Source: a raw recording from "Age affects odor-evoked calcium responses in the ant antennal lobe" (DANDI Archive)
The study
The authors image odour responses in the antennal lobe of living clonal raider ant workers (Ooceraea biroi) about two weeks old (nurse-like) or two months old (forager-like), to ask whether odour coding differs with age. Ants receive five general odorants, two alarm pheromones or paraffin oil solvent; odours are at 3% or 48%.

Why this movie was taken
It is one of many recordings in that comparison, not chosen for what it shows. A 20-day-old clonal line B ant (ie1-DsRed, ObirOrco-QF2, 15xQUAS-GCaMP6s) is given 48% 4-methyl-3-heptanol, an alarm pheromone, triggered from 2.4 to 7.4 s. Two-photon GCaMP6s reports calcium in Orco-positive olfactory sensory axons in the glomeruli. Right lobe; up is lateral, right anterior, though the picture may be rotated or mirrored. Top row: mean of 4 planes 25-70 µm deep; bottom: 4 planes 85-130 µm deep. Left: fluorescence, contrast set separately per row. Right: dF/F against the first 3 volumes (dark grey no change, brighter a rise, black a fall). 40 volumes, 1.21 s apart, 0-47.18 s; 0.385 µm pixels. Only 8 of 33 planes are used, so some glomeruli are missed. Planes are aligned in x and y only; depth shifts can cause flicker or lobe-wide mottling, and bleaching is uncorrected.

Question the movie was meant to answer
Does calcium in the glomeruli change around this stimulus, and if so where, when and for how long?

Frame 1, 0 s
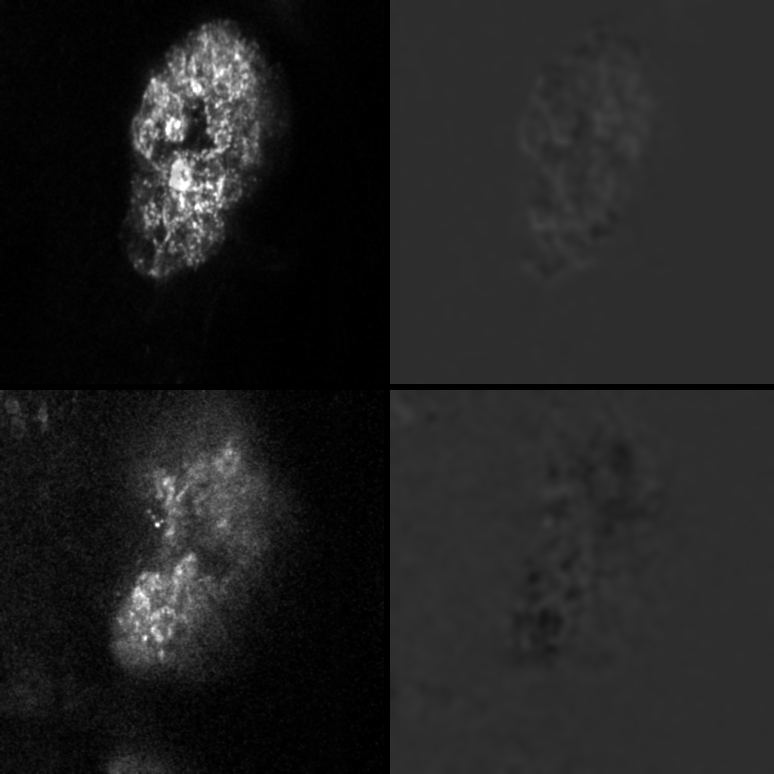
The antennal lobe is the ant's first olfactory relay, and here GCaMP6s fills the endings of Orco-positive sensory neurons whose cell bodies sit in the antenna. From other work, each neuron generally expresses one odorant receptor, and axons sharing a receptor converge on a glomerulus, about 500 of them in this species. Odour binding opens receptor-Orco channels, spikes travel to the lobe, and calcium enters the terminals and drives transmitter release onto projection neurons and local interneurons, which are unlabelled here. An odour is thus coded by which glomeruli respond, how strongly and for how long. Earlier studies found that alarm pheromones activate only a few glomeruli, so the coming pulse may produce a localized response.

The lobe is at rest, before odour. Sensory terminals pack the shallow planes as a granular mosaic around an axon-poor core, with two compact, brighter glomeruli beside it; these probably hold denser axons, more indicator or higher resting calcium, which fluorescence alone cannot separate. Deeper, one cluster of terminals is clear and the rest is hazier, partly from scattering. No glomerulus stands out in dF/F: the faint mottling, slightly dark in the deep cluster, is within the baseline volumes and probably reflects small depth shifts or noise.

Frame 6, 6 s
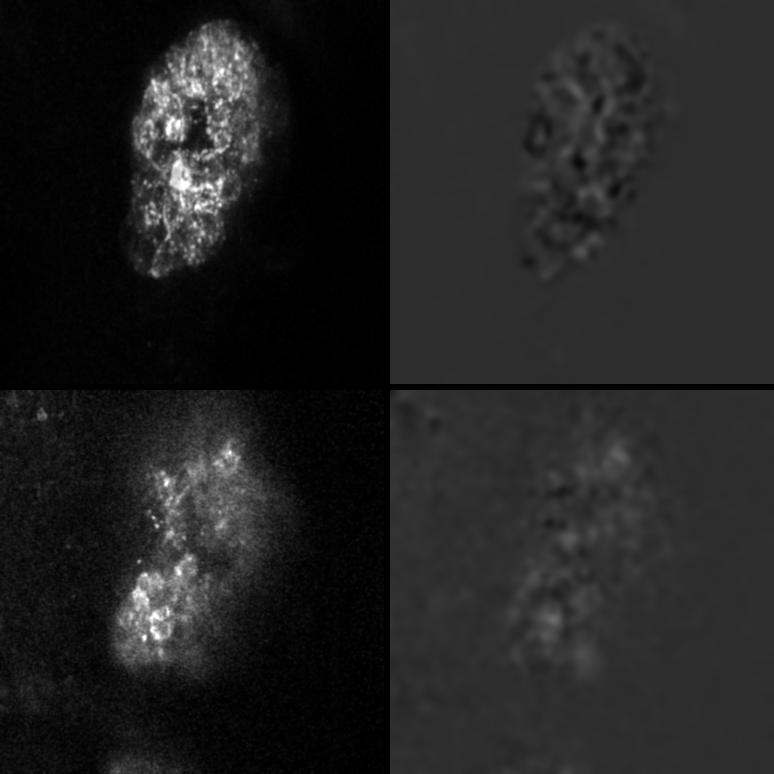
About 3.6 s into the odour command, the first sensory terminals begin to respond. A small rounded patch at the edge of the deep cluster, beside its clearest glomeruli, is barely raised at 5 s and about half again as bright as at rest by 6 s, whereas its baseline volumes vary by only a few per cent. That suits axons sharing one receptor that have begun firing and loading calcium; it is a single volume of rise, so its course is still open.

The other deep rises are less convincing. The spot at the far end of the deep planes and the clearest glomerulus inside the cluster are also raised, but both were already raised at 2 s, a baseline volume, then dipped and returned, so tissue movement in depth probably contributes. The shallow terminals show only interleaved rises and falls, including around the two bright glomeruli, which suggests displacement rather than calcium entry. The lag could combine odour travel to the antenna with GCaMP6s's slow rise.

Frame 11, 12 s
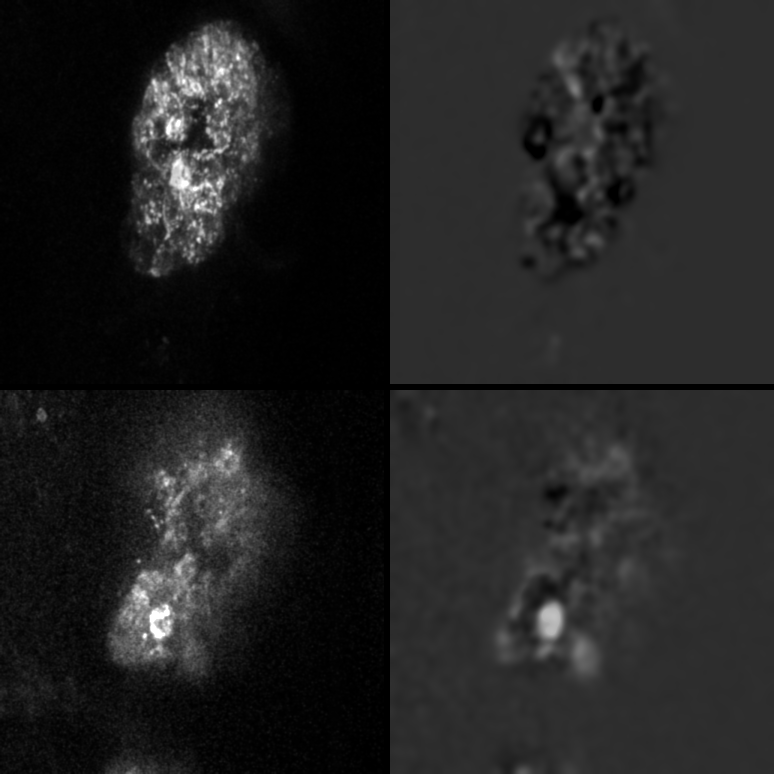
Two deep glomeruli now respond, and a third probably does, still narrow coding of this alarm pheromone. The strongest in dF/F is the clearest glomerulus inside the deep cluster: its sensory terminals are distinctly raised by 7 s, climb further by 10 s and peak at about 12 s, brightening in raw fluorescence too. The patch at the cluster's edge is much dimmer, but for its low resting level it rises more, roughly doubling by 10 s before easing. A small patch on the cluster's opposite edge starts up at 7 s and is about half again as bright as at rest by 12 s. Its onset beside the other two suggests another receptor's axons, although drift could add to it.

All three outlast the command's end at 7.4 s. Lingering odour, continued receptor firing and slow calcium clearance or GCaMP6s decay could all contribute; the rise after 7.4 s suggests that odour was probably still reaching the antenna.

Terminals beside the strong responder darken, as do several shallow patches. Depth drift is the likeliest cause, though lateral inhibition or falling firing cannot be excluded. No shallow glomerulus shows a comparable compact rise.

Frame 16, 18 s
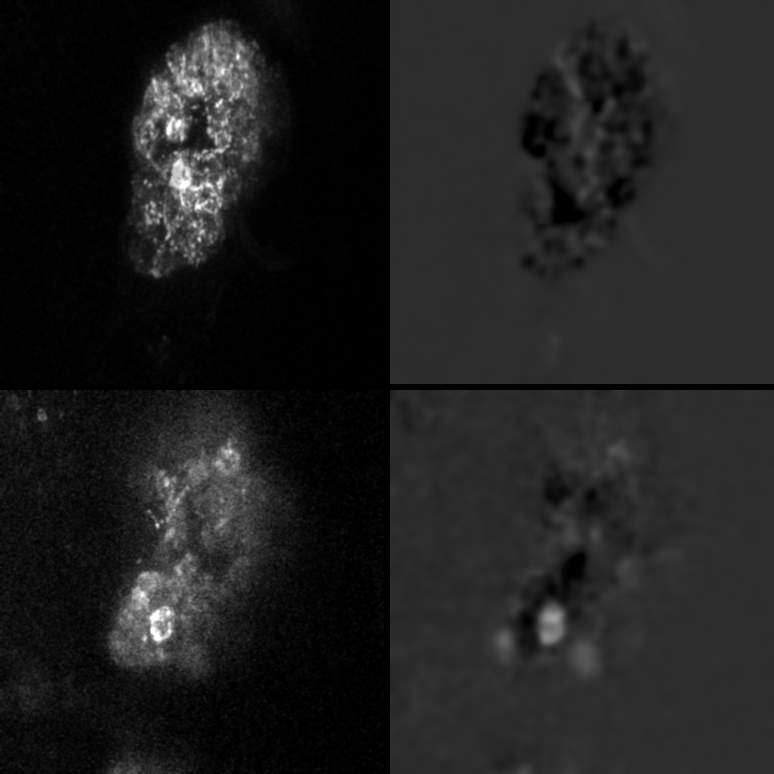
The two clearest alarm responses are now subsiding, but slowly. The strong deep glomerulus dims from 12 s onward in raw fluorescence and dF/F, yet its sensory terminals remain clearly above baseline at 18 s, over 10 s after the command ended. The dimmer responder at the cluster's edge has lost about half of its peak rise. GCaMP6s usually decays within a few seconds, so sensor kinetics alone probably do not explain this tail; residual odour, continued receptor firing or slow calcium extrusion could contribute. In flies, calcium in olfactory sensory axons can also outlast an odour (PMC5960692).

As it dims, the strong glomerulus again shows the bright rim and darker core that it had at rest. In other Hymenoptera, sensory axons often end mainly in the glomerular rim, which may explain this.

The patch on the cluster's opposite edge does not fade with the others: it is still creeping up at 18 s. A third group of sensory axons with a slower time course could do this, since its rise began during the odour. Nearby terminals darken as it sharpens, so depth drift may add to it. Darkening also spreads through the shallow terminals, probably from drift and bleaching; no shallow glomerulus clearly responds.

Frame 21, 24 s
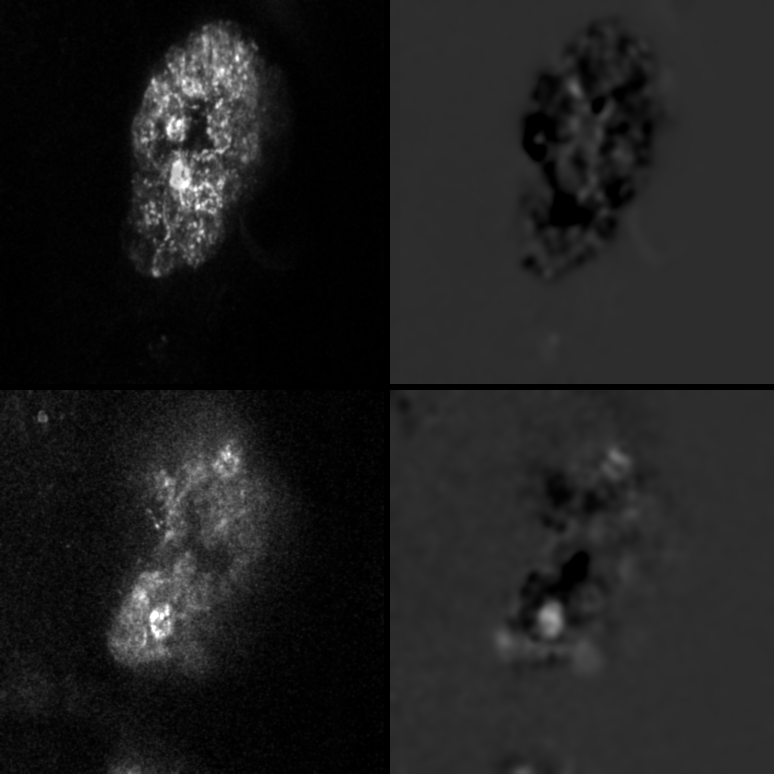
The strong glomerulus is still elevated at 24 s, almost 17 s after the command ended, but its alarm response is fading slowly. Its sensory terminals lose little from 18 s. The dimmer responder at the cluster's edge falls further, to about a third of its peak rise, which looks faint only because it is dim. This is far slower than GCaMP6s decay alone, so lingering odour or continued receptor firing probably contributes.

Slight tissue movement complicates that reading. The strong glomerulus keeps its outline, but its rim breaks into clumps at one end while the other side fades, as if it were being sampled at a slightly different depth. Some of the tail could therefore be displacement, though most of it is too smooth for that.

The patch on the cluster's opposite edge peaks at about 22 s and then eases, now brighter in dF/F than the dimmer responder. That rise and fall, begun during the odour, supports a slow third response. The far-end deep terminals become slightly more compact, but they were unstable before odour and neighbouring terminals darken, so a late response is unconvincing. Shallow terminals darken further, again probably drift and bleaching, with no clear responder.

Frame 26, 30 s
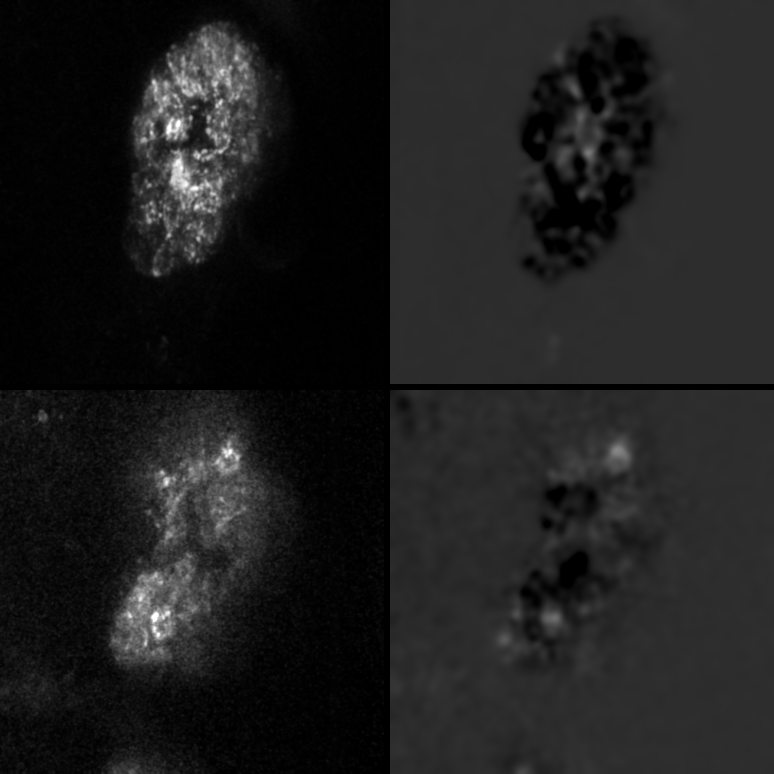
The strong alarm-responsive glomerulus loses most of its remaining signal in this interval. Its sensory terminals are nearly as bright at 27 s as at 24 s, then decline step by step through 28, 29 and 30 s, when they are only about 15% above baseline. The decline is quicker than before but runs over several volumes, and the glomerulus keeps its internal pattern throughout. Falling calcium fits this better than one abrupt depth shift, perhaps as the last odour leaves or receptor firing stops; slow drift still adds uncertainty.

The dimmer responder is close to baseline by 30 s. The patch on the cluster's opposite edge declines more slowly and remains clearly raised, so the three groups of terminals do not recover together.

The far-end deep glomerulus is now the brightest rise, peaking around 28-29 s. It climbs as other terminals fall, more than 20 s after the odour command ended, and the same site also brightens late in a solvent trial of this ant, so displacement explains it better than delayed receptor firing. Shallow terminals keep darkening gradually, as drift and bleaching would produce, while the bright shallow glomeruli change shape as they are cut at another depth.

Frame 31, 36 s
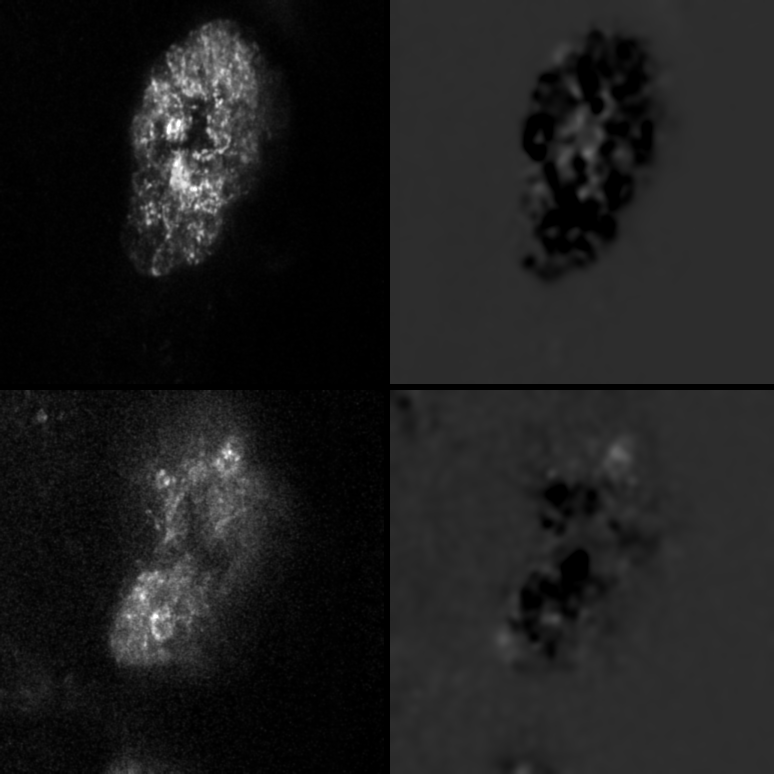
The alarm response has almost ended. The strong deep glomerulus keeps a small rise in dF/F until about 33 s and averages no more than its starting level by 35-36 s, nearly 29 s after the odour command ended; only a faint spot inside it stands out. In raw fluorescence its sensory terminals dim to an open ring with one brighter end, in the same outline as before. That supports real calcium recovery rather than displacement alone. The ring at low signal, like the ring at rest, also suggests that the rim-and-core pattern reflects where the axons end, not just where calcium rose.

The dimmer responder is back at baseline. The patch on the cluster's opposite edge remains raised, making it the slowest of the three to recover, if all of its signal is calcium. A small upward flicker at 33 s appears in all three at once, so it is probably a brief shift in depth.

The far-end deep glomerulus fades too, from about 31 s, but remains the brightest rise. Its unstable history still favours displacement. Shallow and neighbouring deep terminals stay dark without recovering, as expected from lasting drift plus bleaching rather than brief inhibition.

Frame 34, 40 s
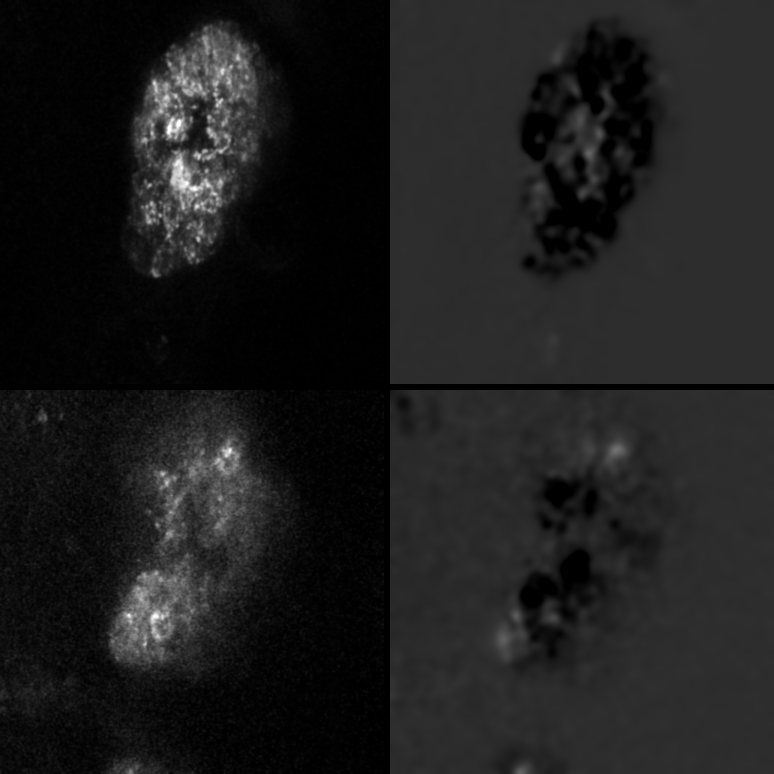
The response of the two clearest glomeruli has effectively ended, and the sensory terminals settle near a new, dimmer baseline. The strong deep glomerulus keeps its open ring in raw fluorescence and only a faint dF/F remnant, which no longer falls clearly between 36 and 40 s. Calcium still being cleared should keep declining, so this remnant is probably mostly an offset from tissue displacement, though weak residual firing cannot be excluded.

The main change is in the patch on the cluster's opposite edge, the slow third responder. It had been declining, but brightens again from 38 s and gains a small neighbouring spot by 39-40 s. It lies at the tissue's outer margin, beside terminals that remain dark, and this second rise comes more than 30 s after the odour command ended. Terminals moving into the imaged planes explain it better than renewed receptor activation; part of this patch's long tail may therefore be positional too. Spontaneous activity is possible but unsupported.

The far-end deep glomerulus stays raised without a clear trend, and the shallow terminals stay dark, again consistent with a lasting shift plus bleaching.

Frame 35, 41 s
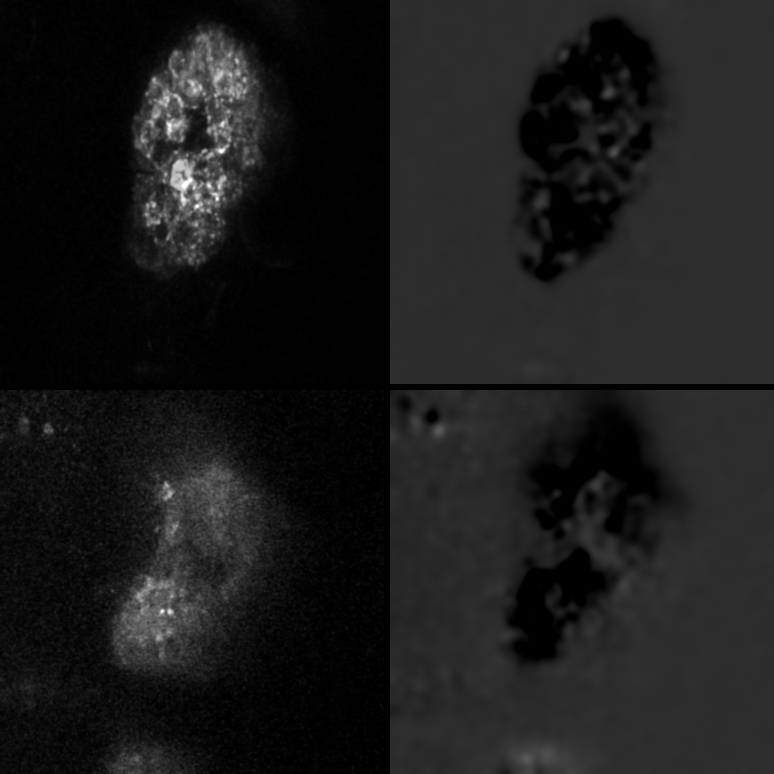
The lobe moves abruptly, and this is not a new odour response. Within one volume the far-end deep glomerulus and the patches at the deep cluster's outer margin vanish, and the strong responder's open ring is replaced by a few bright specks in haze. At the same time many shallow glomeruli gain clear outlines, and one of the two bright shallow glomeruli becomes a compact, sharply bounded body. Falling calcium could dim terminals, but it would not redraw glomeruli at both depths at once, so the brain has probably shifted in depth. Muscle contraction or gut movement could cause this, but neither is visible here.

The lobe-wide darkening is therefore probably displacement rather than inhibition. Because nearly every deep structure disappears together, the loss of the late deep rises does not tell whether they were calcium or position. The strong responder's remaining calcium can no longer be judged from dF/F. The newly exposed shallow outlines are consistent with sensory axons ending toward glomerular rims.

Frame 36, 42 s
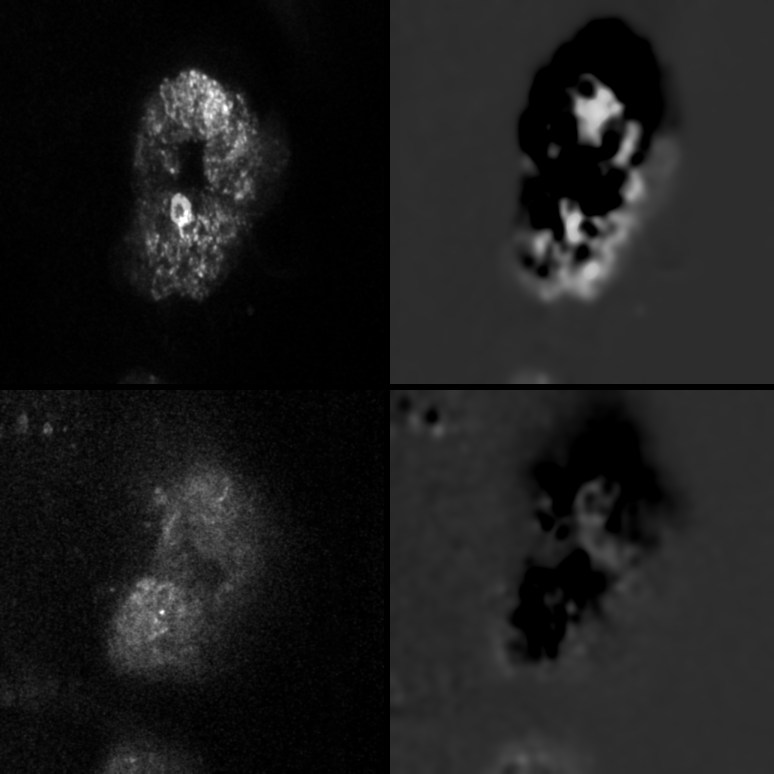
The brain keeps moving, so the large shallow rises are displaced terminals rather than a second alarm response. One end of the shallow lobe retracts while the opposite end extends. dF/F turns black where labelled terminals have left and bright where they have arrived, mainly along the newly occupied margin and beside the core. Receptor firing could not shift the lobe's outline, and the odour command ended about 35 s ago.

The glomeruli are also cut at another level. The compact bright glomerulus moves toward the extending end and becomes a ring with a short stalk, consistent with axons lining its rim and perhaps entering as a bundle. Its bright partner beside the core is no longer distinct. A labelled structure beyond the lobe, previously clear only in deep planes, now appears in the shallow ones, so tissue has probably risen.

Deep terminals blur further, leaving the strong responder unidentifiable and its calcium unreadable.

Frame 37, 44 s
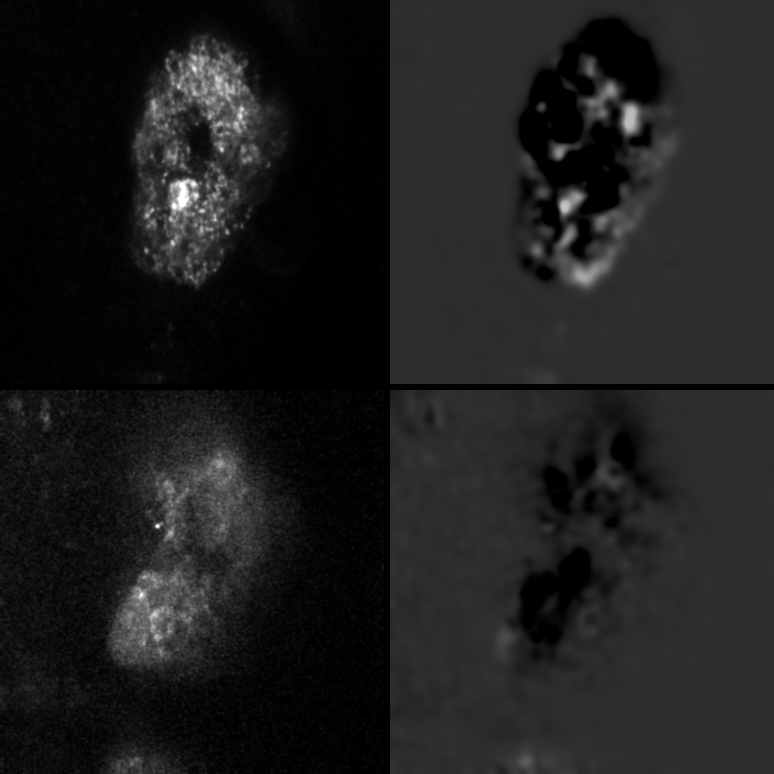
The brain is now swinging partly back toward its earlier position, so this is mechanical recovery rather than another round of receptor firing. The retracted end of the shallow lobe extends again while the opposite end pulls in, and both the darkening where terminals had left and the brightening where they had arrived shrink. The labelled structure beyond the lobe almost leaves the shallow planes, as expected if tissue that had risen is sinking. This reversal within one or two volumes suits a brief muscle contraction or gut movement, though neither is visible.

The bright shallow glomerulus changes from a stalked ring to a more filled body, probably because its terminals are cut at another level. A few shallow patches stay raised, but they reshape with the tissue.

Deep terminals regain some glomerular texture, including a small ring inside the cluster that may be the strong responder. Its dF/F shows no clear rise, so nothing suggests renewed alarm activity, but displacement still prevents a calcium reading.

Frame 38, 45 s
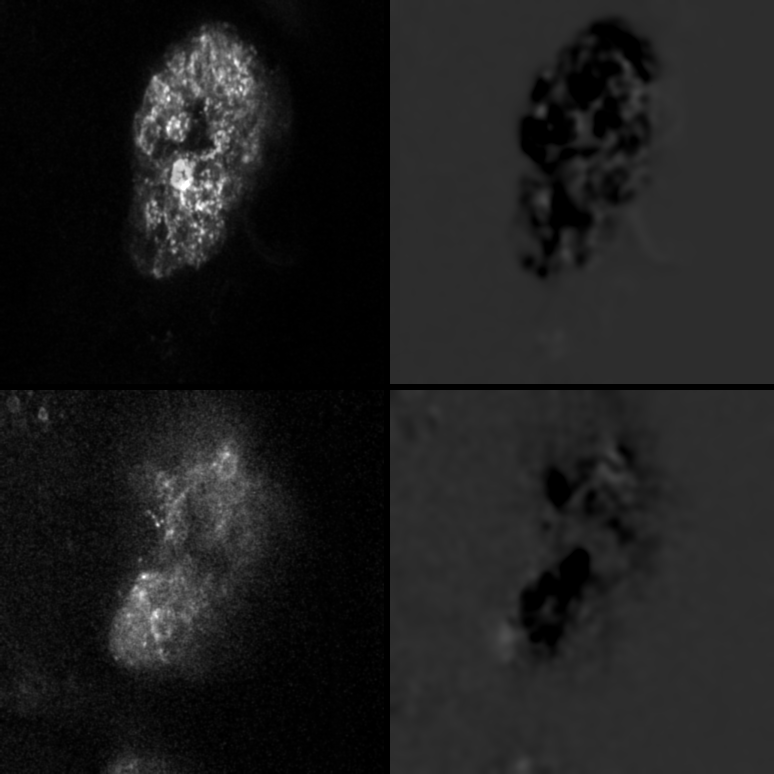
The brain continues to settle back, and the apparent shallow rises disappear with the movement, confirming that they were displaced terminals rather than a second alarm response. Within one volume the lobe's retracted end extends further, the opposite end withdraws, and the bright dF/F along that margin and beside the core is lost. GCaMP6s rarely clears so completely in about a second, and the lobe's outline changes at the same time.

Shallow glomeruli regain sharp outlines. The brightest moves back toward the core as a compact body with a small dark centre, and a second ringed glomerulus reappears nearby, possibly its earlier bright partner. Both fit sensory axons ending mainly near the rim.

Recovery is incomplete: shallow and deep terminals remain largely darker than baseline, probably from residual depth offset plus bleaching. The far-end deep glomerulus shows a ring but only streaky dF/F, and the strong responder's likely ring shows no rise, so no renewed odour response is evident.

